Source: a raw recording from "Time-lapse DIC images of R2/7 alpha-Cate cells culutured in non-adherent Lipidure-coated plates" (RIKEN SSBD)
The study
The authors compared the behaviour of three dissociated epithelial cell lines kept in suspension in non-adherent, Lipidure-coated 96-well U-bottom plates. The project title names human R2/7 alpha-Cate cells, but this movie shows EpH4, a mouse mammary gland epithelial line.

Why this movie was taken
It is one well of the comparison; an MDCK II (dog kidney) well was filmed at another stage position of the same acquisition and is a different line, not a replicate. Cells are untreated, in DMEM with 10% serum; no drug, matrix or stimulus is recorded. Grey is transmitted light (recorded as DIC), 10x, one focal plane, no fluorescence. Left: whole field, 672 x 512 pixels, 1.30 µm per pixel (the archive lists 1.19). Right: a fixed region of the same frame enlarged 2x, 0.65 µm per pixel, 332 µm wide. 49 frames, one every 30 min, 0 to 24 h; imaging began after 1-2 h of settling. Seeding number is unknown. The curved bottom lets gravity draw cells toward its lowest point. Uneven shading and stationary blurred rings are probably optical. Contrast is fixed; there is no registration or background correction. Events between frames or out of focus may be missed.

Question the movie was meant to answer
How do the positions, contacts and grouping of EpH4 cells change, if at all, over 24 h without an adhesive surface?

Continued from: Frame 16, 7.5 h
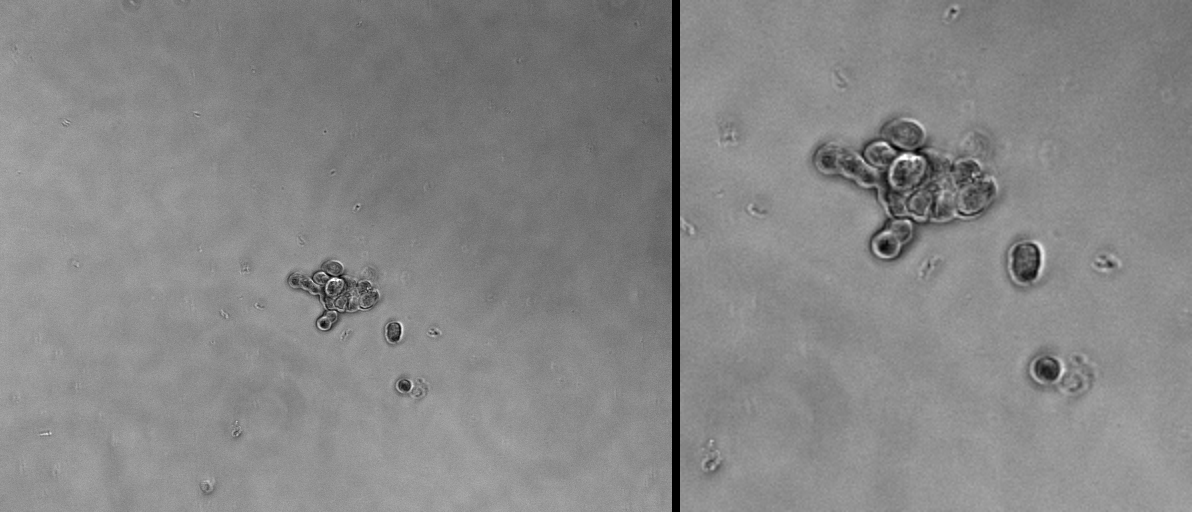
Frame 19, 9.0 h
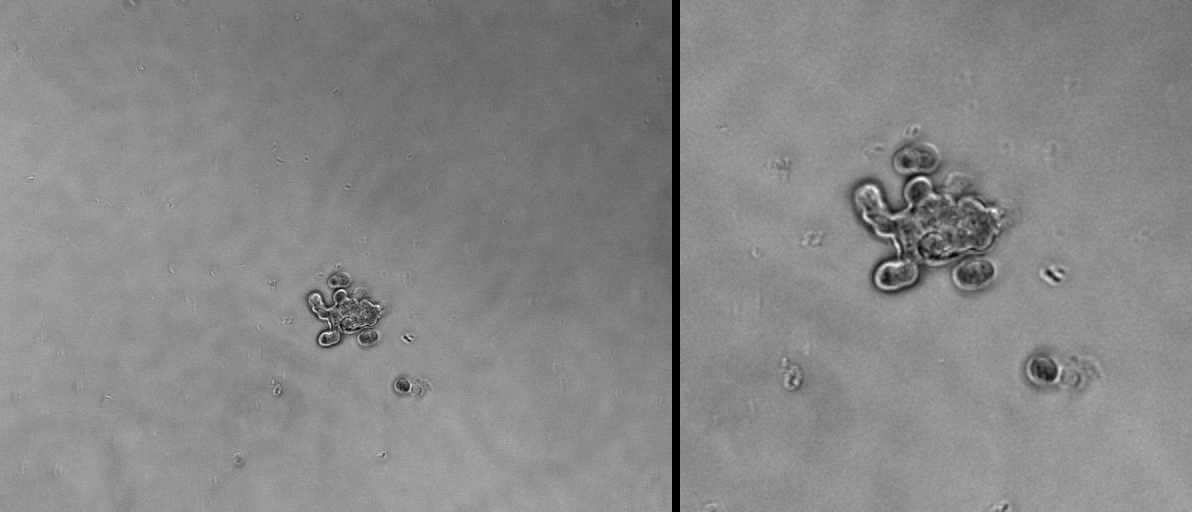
The EpH4 cells are compacting locally, tightening contacts within the body and its arms without rounding up the whole cluster. Core cell outlines, readable at 7.5 h, merge by 8.5 h into a granular mass with a shared, scalloped edge. Defocus may help blur them, but the lower pair also loses its notch by 8.0 h and stays capsule-shaped through 9.0 h, even while turning. Contact widening through cadherin and local relaxation of cortical actin probably explains this.

The arms remain extended, and the core stays about 65–70 µm across. Clockwise turning almost stops by 8.0 h; core, tail and lower pair then swing back anticlockwise together, by roughly 20–30°, and return clockwise by about 25° at 9.0 h. Such a shared to-and-fro swing suits one linked body better than independent arms, and does not require a steady internal drive. The upper oval separates narrowly but swings too, so flow or a link out of focus may move it. Ragged material on the right edge could be blebs or fragments.

The far-right doublet now abuts the cluster or nearly does, after moving about 7, 33, then 9 µm per 30 min. This uneven approach weakens my simple flattening-slope explanation; flow or intermittent sticking probably contributes.

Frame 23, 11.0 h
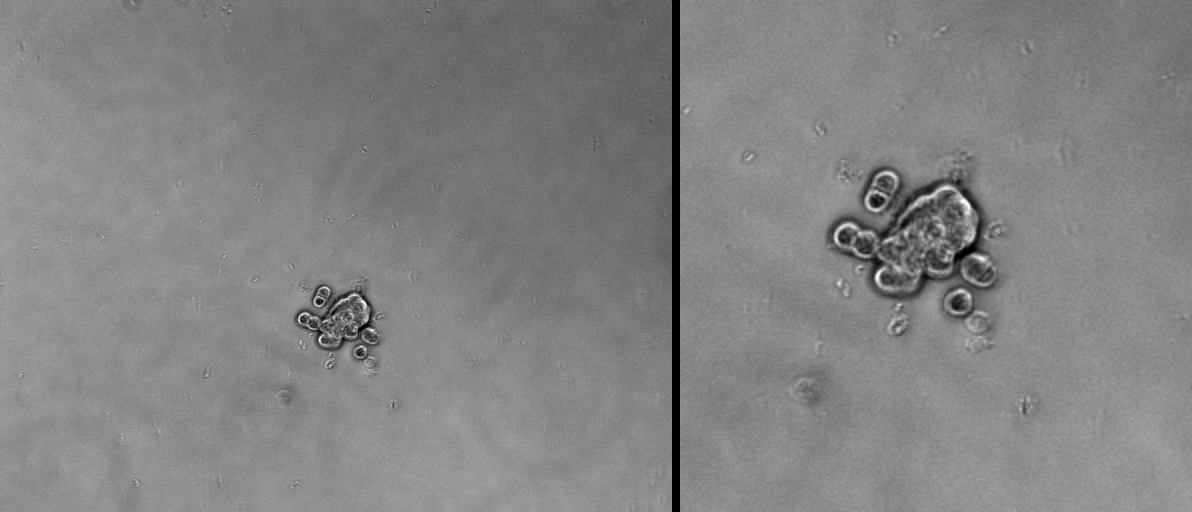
The EpH4 core is strengthening its shared boundary while its arms stay attached. Its scalloped edge becomes much smoother by 10.5 h, small cells on the upper shoulder merge into its outline or disappear behind it, and the lower-left pair loses its narrow stalk to sit flush by 11.0 h. Cadherin contacts that widen while cortical actomyosin tightens the free surface would explain this. The core does not shrink, so this is mainly contact remodelling; the left arm remains lobed.

The cluster turns clockwise until 9.5 h, by roughly 10–30°, then reverses by roughly 50–60°. The detached upper doublet and nearby fragments also swing anticlockwise, which makes flow a stronger candidate for the torque than I allowed earlier, though uneven settling or a hidden link remains possible.

The right-hand doublet retreats by about 20 µm by 9.5 h, then returns to abut the core, so its 9.0 h proximity was not firm adhesion. The lower-right single cell comes free and moves in by about 70 µm, still beside its pale body, which is therefore probably attached.

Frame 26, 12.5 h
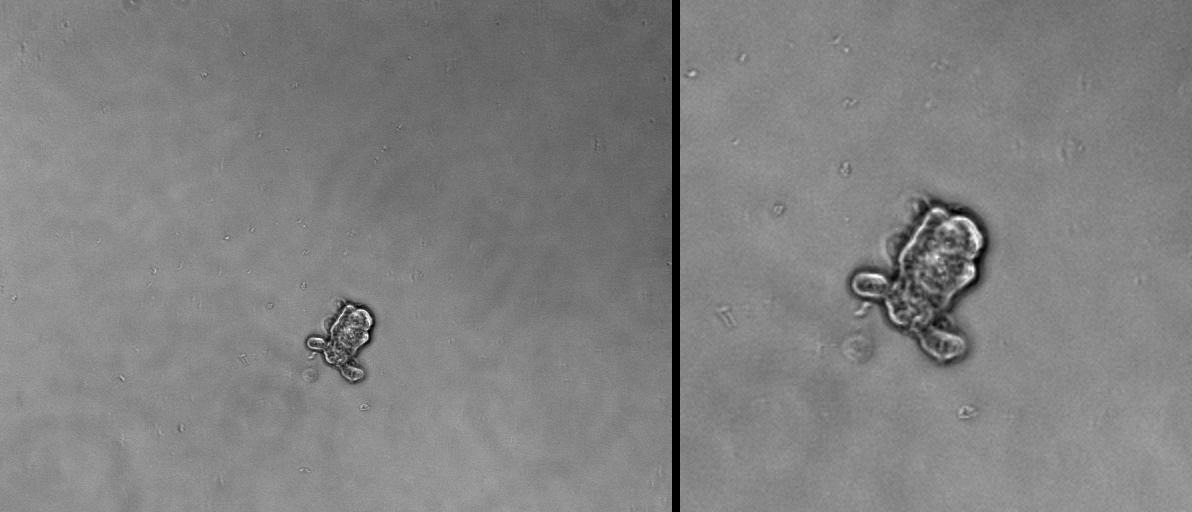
The EpH4 cells are completing their gathering: nearly all recognisable stragglers now belong to one aggregate. The right-hand doublet and lower single cell join the lower edge by 11.5 h and stay there. By 12.5 h a smooth, elongated lobe replaces them, so these late arrivals have probably widened their contacts, although the single cell may instead have merged into the core. The upper-left doublet closes its gap by 11.5 h and becomes a smooth capsule with an attached base. The old two-cell left arm is hard to follow and may have been absorbed or hidden.

The core turns about 30° anticlockwise, while the doublets swing opposite ways toward its lower end. Neither rigid turning nor a simple vortex explains that, so I now give flow less weight; cells probably slide along, or are pulled through, remodelling cadherin contacts.

Compaction remains uneven: the core is still about 75–80 µm long, and its right edge has become notched again, reversing some of the smoothing seen at 10.5 h. The pale body stays beneath the newly joined single cell until 12.0 h and is not identifiable at 12.5 h. A different faint, cell-sized disc meanwhile drifts in by about 45 µm from the lower left and stops short of the aggregate.

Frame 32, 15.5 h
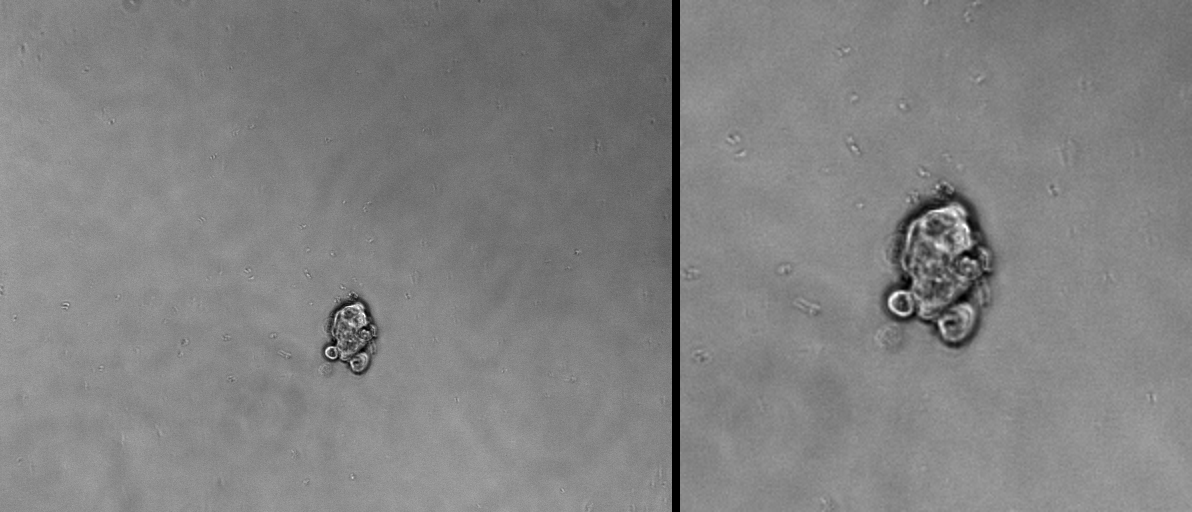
The EpH4 cells are drawing their protruding groups closer to the core, but the aggregate reshapes unevenly. The core and left doublet turn anticlockwise together, by roughly 25–30° until 13.5 h, so their junction transmits force. Turning then largely stops and the lower lobe sits closer by 14.0 h. The aggregate's outline falls from about 100 by 80 to 87 by 65 µm, consistent with widening cadherin contacts and actomyosin tension, though rolling in depth could foreshorten it.

Rounded cell tops appear at the upper end at 13.5 h and smooth by 14.0 h; a narrow waist opens at 14.5 h and fills by 15.5 h. Remodelling or rolling could cause both. The left doublet becomes one bright circle, probably end-on or with one cell absorbed. A ring-like body on the right from 15.0 h could be a rounded or dying cell.

The faint disc that drifted in from the lower left stays beside the aggregate without visibly joining, so closeness alone does not incorporate it. It may be a dead cell or one lying at another height.

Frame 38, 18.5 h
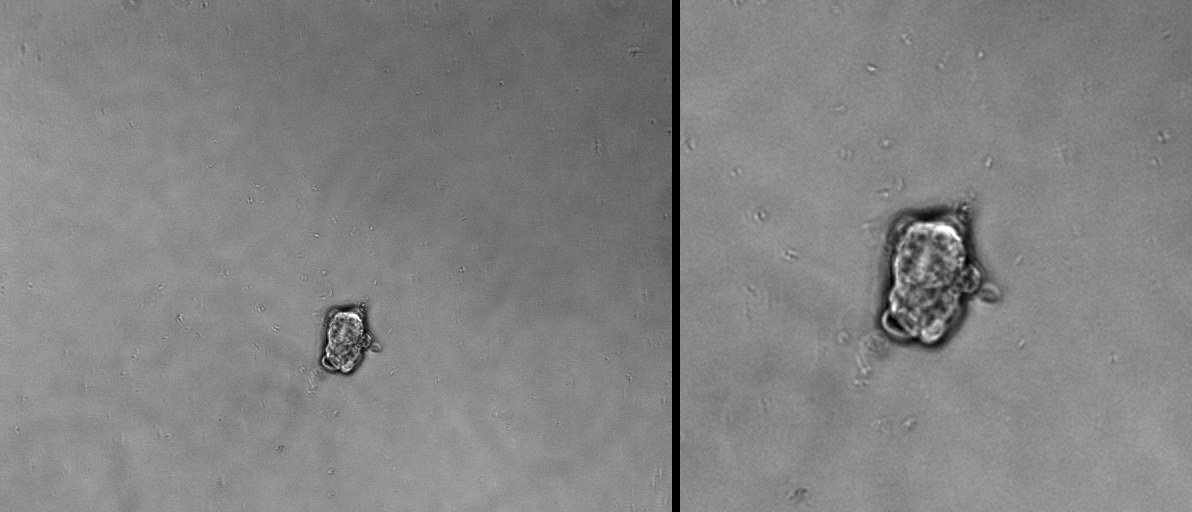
The EpH4 aggregate is absorbing its last protruding cells into a shared outline. The lower lobe broadens its join by 16.0–16.5 h and merges into the core by 17.0 h, then stays there, so this looks more durable than earlier smoothing. The round left-hand cell flattens into a crescent against the core between 16.5 and 17.5 h. Contact widening through cadherin, with actomyosin tension at the free surface, would explain both. The body shortens from about 89 to 77 µm but remains oblong and bumpy, so it has not reached a sphere. It tilts clockwise until 17.5 h, then back, without sustained rotation.

The right-hand ring-like cell resists incorporation: its centre brightens at 16.5–17.0 h, then dulls as a granular bulge and an outer oval piece project. It is probably dying or being excluded, though division or exposure by rolling is possible. The faint disc still stays apart; it looks more granular at 18.5 h, when small fragments lie beside it.

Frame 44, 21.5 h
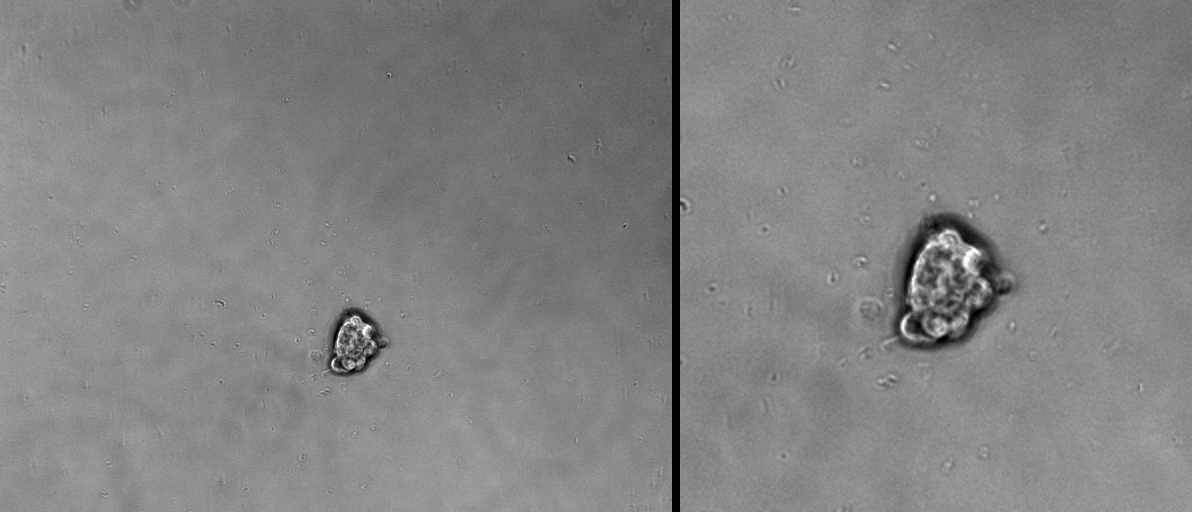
The EpH4 aggregate is now remodelling more than compacting: it shortens only slightly, from about 77 to 72 µm, while its right flank broadens. The crease between its upper and lower parts is sharpest at 20.0 h, then fills by 20.5 h as rounded cells emerge on that flank. The aggregate leans clockwise from 20.0 to 21.0 h, then partly back, so cells sliding along cadherin contacts or the whole body rolling in depth could each explain the new outline.

The ring-like cell widens its base by 20.0 h and lies within the flank by 21.0 h, with only the small oval piece still protruding. This weakens my 18.5 h reading of exclusion and favours incorporation. The lower-left cell stays attached but bulges again as a rounded lobe, so its flattening was reversible.

The faint disc keeps an intact round outline. It drifts about 20 µm along the left side, separated from the aggregate, and is probably an unincorporated or dead cell.

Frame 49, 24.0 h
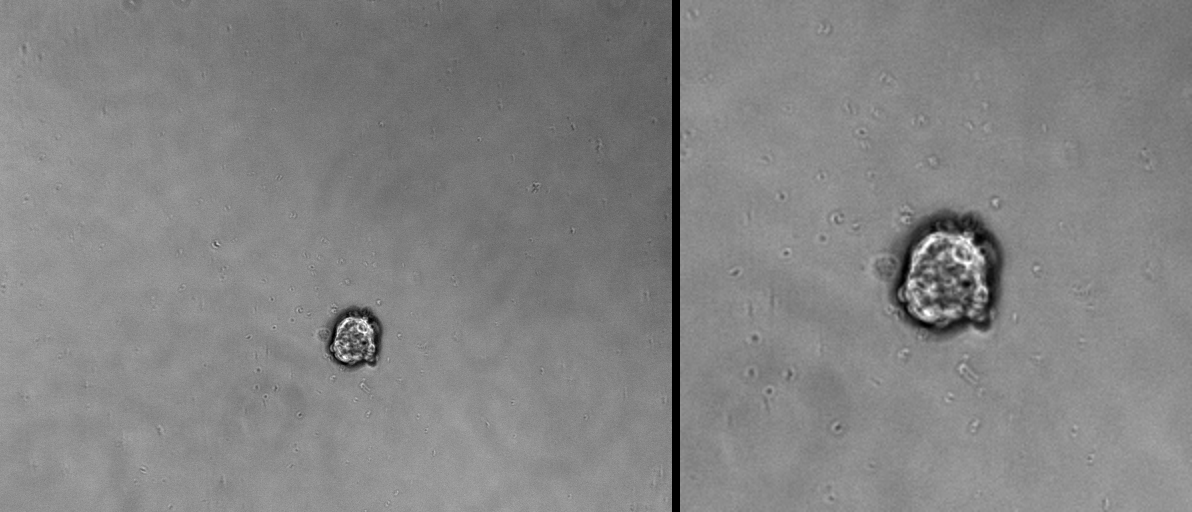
The EpH4 aggregate is resuming compaction while its cells rearrange. It shortens from about 72 to 60 µm with little change in width and becomes nearly round, although rolling in depth could contribute. The lower-left lobe shrinks to a shallow bump by 23.0 h, so its 21.5 h bulging was temporary. Widening cadherin contacts and cortical tension probably draw it in.

The body and that lobe turn clockwise together by roughly 20° until 22.5 h, then move slightly back and stay nearly still, so much of this motion is shared by linked cells. The oval piece swings roughly twice as far, to the lower right, mostly by 22.5–23.0 h, which suggests that it also slides or hangs on a flexible contact. The faint disc also drifts clockwise by about 25 µm until 23.0 h, so flow or a weak link regains weight.

The surface remains uneven: the oval piece protrudes, and dark granular material edges the top, perhaps blebs, debris or defocused cells. After 24 h without an adhesive surface, gathered EpH4 cells have formed one cohesive, compact aggregate, though not a smooth sphere; no lumen is evident.

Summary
EpH4 cells, denied a surface to grip, group in two overlapping steps: transport brings them together, then cell–cell adhesion holds and reshapes them. From 0 to 2.5 h, dispersed singles, pairs and a triplet converge into a loose patch of about 20 cells. Gravity on the curved bottom is the likely driver, since the cells stay round and come from several directions, though flow may add to it; faint bodies that are probably dead drift in too, so cell activity is not required. Four cells probably divide, by 2.0, 3.0, 3.5 and 4.5 h. By 5.5 h the patch has drawn into a partly stacked cluster with a trailing chain. It turns mainly clockwise to about 9.5 h, with a brief swing back at 8.0–8.5 h, then anticlockwise to about 13.5 h, while its core cells merge outlines (7.5–11.0 h). The last recognisable stragglers join by 11.5–12.5 h. Protruding groups are then absorbed, with reversals, and the aggregate shortens from about 89 µm at 15.5 h to 60 µm at 24.0 h. Widening cadherin contacts and cortical actomyosin tension would explain this, as in other systems (PMC3722483), but neither was imaged.

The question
Over 24 h, separated EpH4 cells become one cohesive, compact aggregate with a nearly round outline. The movie answers this clearly for positions and grouping: cells are dispersed at 0.0 h, a loose patch at 2.5 h, a lobed cluster at 5.5 h, one body with arms at 12.5 h and compact at 24.0 h. It answers only partly for contacts. Groups that turn and deform without separating, and outlines that merge between 7.5 and 11.0 h, support adhesion that strengthens, but overlap, rolling and defocus hide individual junctions. Depth is unknown: aggregates of another mouse mammary line, HC11, were still discoid at 24 h (PMC6361217). It cannot identify the molecules or separate gravity from flow. In the MDCK II well of the same acquisition, cells also gathered, but at 24 h they formed several rounded bodies touching in a row, so a curved bottom alone does not dictate one round aggregate. One well per line gives no reproducibility, and starting numbers may differ.

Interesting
1. Single large cells were replaced by touching pairs by 2.0, 3.0, 3.5 and 4.5 h. Anchorage loss may not block cells already committed to mitosis, and division would seed some groups. Moderately sure; no furrow was caught. Test with a histone reporter, imaged every few minutes.

2. The cluster turned clockwise, swung back and forth between 8.0 and 9.0 h, then reversed, while attached doublets swung in opposite directions (11.0–12.5 h). Its cells may slide along contacts under actomyosin tension, making it behave like a slow fluid. The motion is fairly sure, the cause is not. Track labelled nuclei in 3D with tracer beads to report flow, with and without blebbistatin or E-cadherin blockade.

3. A faint, cell-sized disc drifted in separately from 10.5 h and stayed beside the aggregate from 12.5 to 24.0 h without visibly joining, whereas the ring-like cell was apparently incorporated by 21.0 h. The disc may be dead or lack functional cadherin. Its persistence is fairly sure, its identity is a guess. Test with a viability dye, annexin V and E-cadherin staining.

